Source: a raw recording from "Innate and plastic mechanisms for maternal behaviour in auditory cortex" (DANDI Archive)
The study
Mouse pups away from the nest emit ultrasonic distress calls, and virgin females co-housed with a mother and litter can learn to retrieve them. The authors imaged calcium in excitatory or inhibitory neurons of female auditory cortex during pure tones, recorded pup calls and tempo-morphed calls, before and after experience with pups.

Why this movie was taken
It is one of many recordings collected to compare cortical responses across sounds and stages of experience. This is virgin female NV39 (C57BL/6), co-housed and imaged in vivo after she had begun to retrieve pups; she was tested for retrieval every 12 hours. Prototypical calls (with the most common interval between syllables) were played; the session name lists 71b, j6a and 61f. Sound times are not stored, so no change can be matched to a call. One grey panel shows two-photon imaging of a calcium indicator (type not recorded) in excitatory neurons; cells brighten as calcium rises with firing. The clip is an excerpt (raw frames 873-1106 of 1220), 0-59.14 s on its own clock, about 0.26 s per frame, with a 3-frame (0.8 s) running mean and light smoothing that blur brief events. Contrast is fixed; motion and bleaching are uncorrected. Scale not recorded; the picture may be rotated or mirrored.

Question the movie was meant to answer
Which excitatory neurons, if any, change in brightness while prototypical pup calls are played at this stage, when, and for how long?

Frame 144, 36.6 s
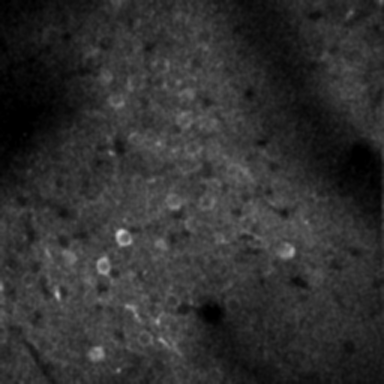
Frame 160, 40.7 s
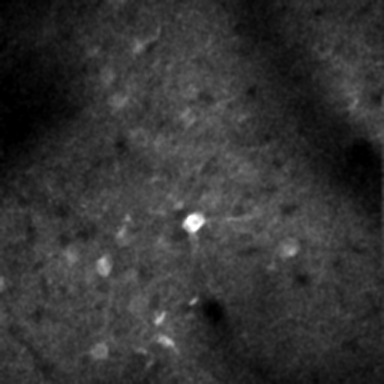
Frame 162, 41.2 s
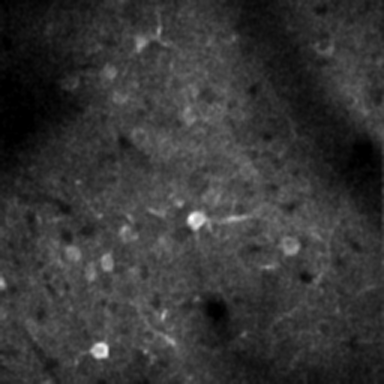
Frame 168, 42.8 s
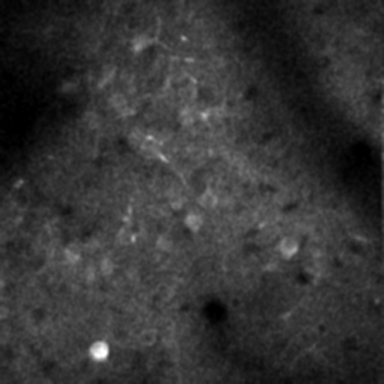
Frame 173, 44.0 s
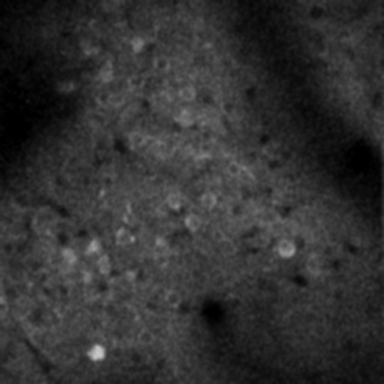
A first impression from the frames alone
A co-active group recurs in a similar order but at a different speed. Seen: near 36-37 s the upper cell and left neurites brighten, the lower cell follows within about half a second, and the elbow dendrite flares by about 37 s. Near 57-59 s the upper cell and the same neurites lead, the lower cell reaches its limit about 1.3-1.5 s later, and the dendrite begins last. The notes report the shared membership but not the similar order with stretched timing. Inference: local recurrent connections or a staggered common input could preserve order. Two events cannot establish a sequence, and the running mean blurs onsets.

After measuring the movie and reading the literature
Same brain cells reunite, but not in order
In a mouse's hearing cortex, two cells and nearby fibres often light up together, but in a second recording of the same spot the first cell to start changes, so two similar-looking events do not show a replayed sequence.

What could not be run comes first: sound times and unaveraged full recordings are unavailable, so neither the cause nor call dependence was tested. What went against even the modest claim: counting events, the upper cell U has the lower cell L within 2 s in 2 of 4 main events, 4 of 6 in the second recording and 2 of 2 at baseline, none significant alone (p 0.25, 0.22, 0.08).

The reader's description is right. In both main-movie events, U leads and neurite N follows; L rises 0.46 s and then 0.86 s after U, at every threshold tried. The stretch is weaker than it looked: in the second event L makes an early small step near U's onset, and the elbow dendrite E is cut off by the end of the excerpt. In the first event L and E are tied. Movement, focus and the running mean did not create the U-before-L stagger.

The ordered sequence fails the reader's own test. In a second recording of the same field, four joint events give L first twice, U first once and one unresolved. Together, after retrieval began, U leads in 3 of 6 joint events, L in 2, and 1 is unresolved. E, last or tied last in the main movie, rises with or before U in one of these and is absent in another.

What remains is co-activity. With movement bouts masked, U-L, U-N and U-E traces correlate at 0.79, 0.87 and 0.77 in the main movie and 0.57, 0.68 and 0.64 in the second; without masking and local background subtraction U-L fell to 0.17. A pair in the identical relative position is also co-active before co-housing (r 0.76), so coupling, if these are the same cells, would not need pup experience. N fires without U in 4 of 8 events in the second recording. Such neighbourhoods are not rare: 22 of 107 active spots in the main movie and 3 of 112 in another mouse have three or more comparably correlated neighbours, some perhaps parts of one cell.

Shared input is a reasonable inference but untested, and everything about U and L comes from one mouse. Recurring ensembles with changing membership are known (PMC8376248), as are variable auditory ensembles (PMC12685297) and time-warped spike differences (PMC8322153). The source paper could not be opened. The sequence claim should be dropped; the co-activity is ordinary.

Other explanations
1. Fixed sequence at variable speed (the reader's idea). For: 2 of 2 main events have U before L. Needs: the same order in further joint events. Result: L leads in 2 of 4 events of rec_15980990; E, last or tied last in main, rises with or before U at frame 161 and is essentially absent at 195. About 5%.

2. Call-specific order. For: 990 also contains non-prototypical calls. Untestable without sound times. About 15%.

3. Chance overlap of independently active cells. For: the U-L event-count tests above are mostly not significant. Against: trace correlations and a pair in the same relative position co-active in three movies. About 10% for U-L; N and E with U in main are 3 of 3 each (p 0 of 2000), but in 990 N is 4 of 8 (p 0.31) and E is 3 of 4 (p 0.07).

4. Neurites belong to U or L, so members are counted twice. For: N-U r 0.87 in main. Against: N has 4 of 8 events without U in 990. Does not explain U-L. E probably belongs to an unseen cell (inference from its long process).

5. Movement or focus. Against: both main events and 3 of 4 in 990 begin in still periods; the frame-79 event follows a large movement. Below 3% as cause of brightening; arousal as common input stays open.

6. Blur, burst size or truncation shaping the apparent stretch. For: weak first step of L in event 2 and E cut off by the clip end. Plausible for the stretch; does not create the U-before-L sign.

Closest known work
Nearest, PMC8376248 (opened at passages): recurring co-active pyramidal groups in mouse visual cortex with partly changing membership, tested by circular shift; it also reports temporal sequences persisting across days within about 1 s windows. Same: recurring co-activity. Differs: area, scale, and here order does not persist. Left as new: only an example in auditory cortex of one pup-experienced mouse.

PMC8322153 (opened at passages): rat somatosensory cortex, pairwise spike-time differences stretched or compressed by shared excitability. Same: stretched timing. Differs: finer spike timing in anaesthetised rats; here 0.3-1 s calcium lags that change sign.

PMC12685297 (opened at passages): mouse auditory cortex, repeats of one sound activate differing ensembles. Same: variable co-active sets. Differs: tones, holography, no order test in the passages read.

PMC8354639 (opened at passages): noise correlations in mouse auditory cortex similar across spontaneous and sound-driven conditions. Same: persistent pair coupling. Differs: no order in the passages read.

PMC10406814 (not opened): backbone spiking sequences in human cortex. Lead only.

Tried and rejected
Main-movie ROIs transferred to rec_15980981 for N and E were discarded: alignment correlation 0.73 and landmarks offset. The pair was re-centred instead; its vector, (-20, 29) px, equals that in main, which favours the same cells but does not prove it.
All-ROI correlation without local background subtraction or motion masking gave U-L r 0.17 (60th percentile), U-N 0.00 and U-E 0.09 in main; with both it is 0.79, 0.87 and 0.77. The result depends on excluding movement bouts.
A 5-sd detector missed obvious L, N and B events in 990; prominence-based events were used.
The 990 event at 195 is L first at 10-30% of rise but 0 or -1 frame at 50-70%; both baseline events change sign with threshold. All three counted as unresolved.
Derivative lag of U-L: +4 frames in main (p 0 of 500), -1 in 990 (p 0.46), 0 at baseline (p 0.10).
Periodicity with call playback: not testable.

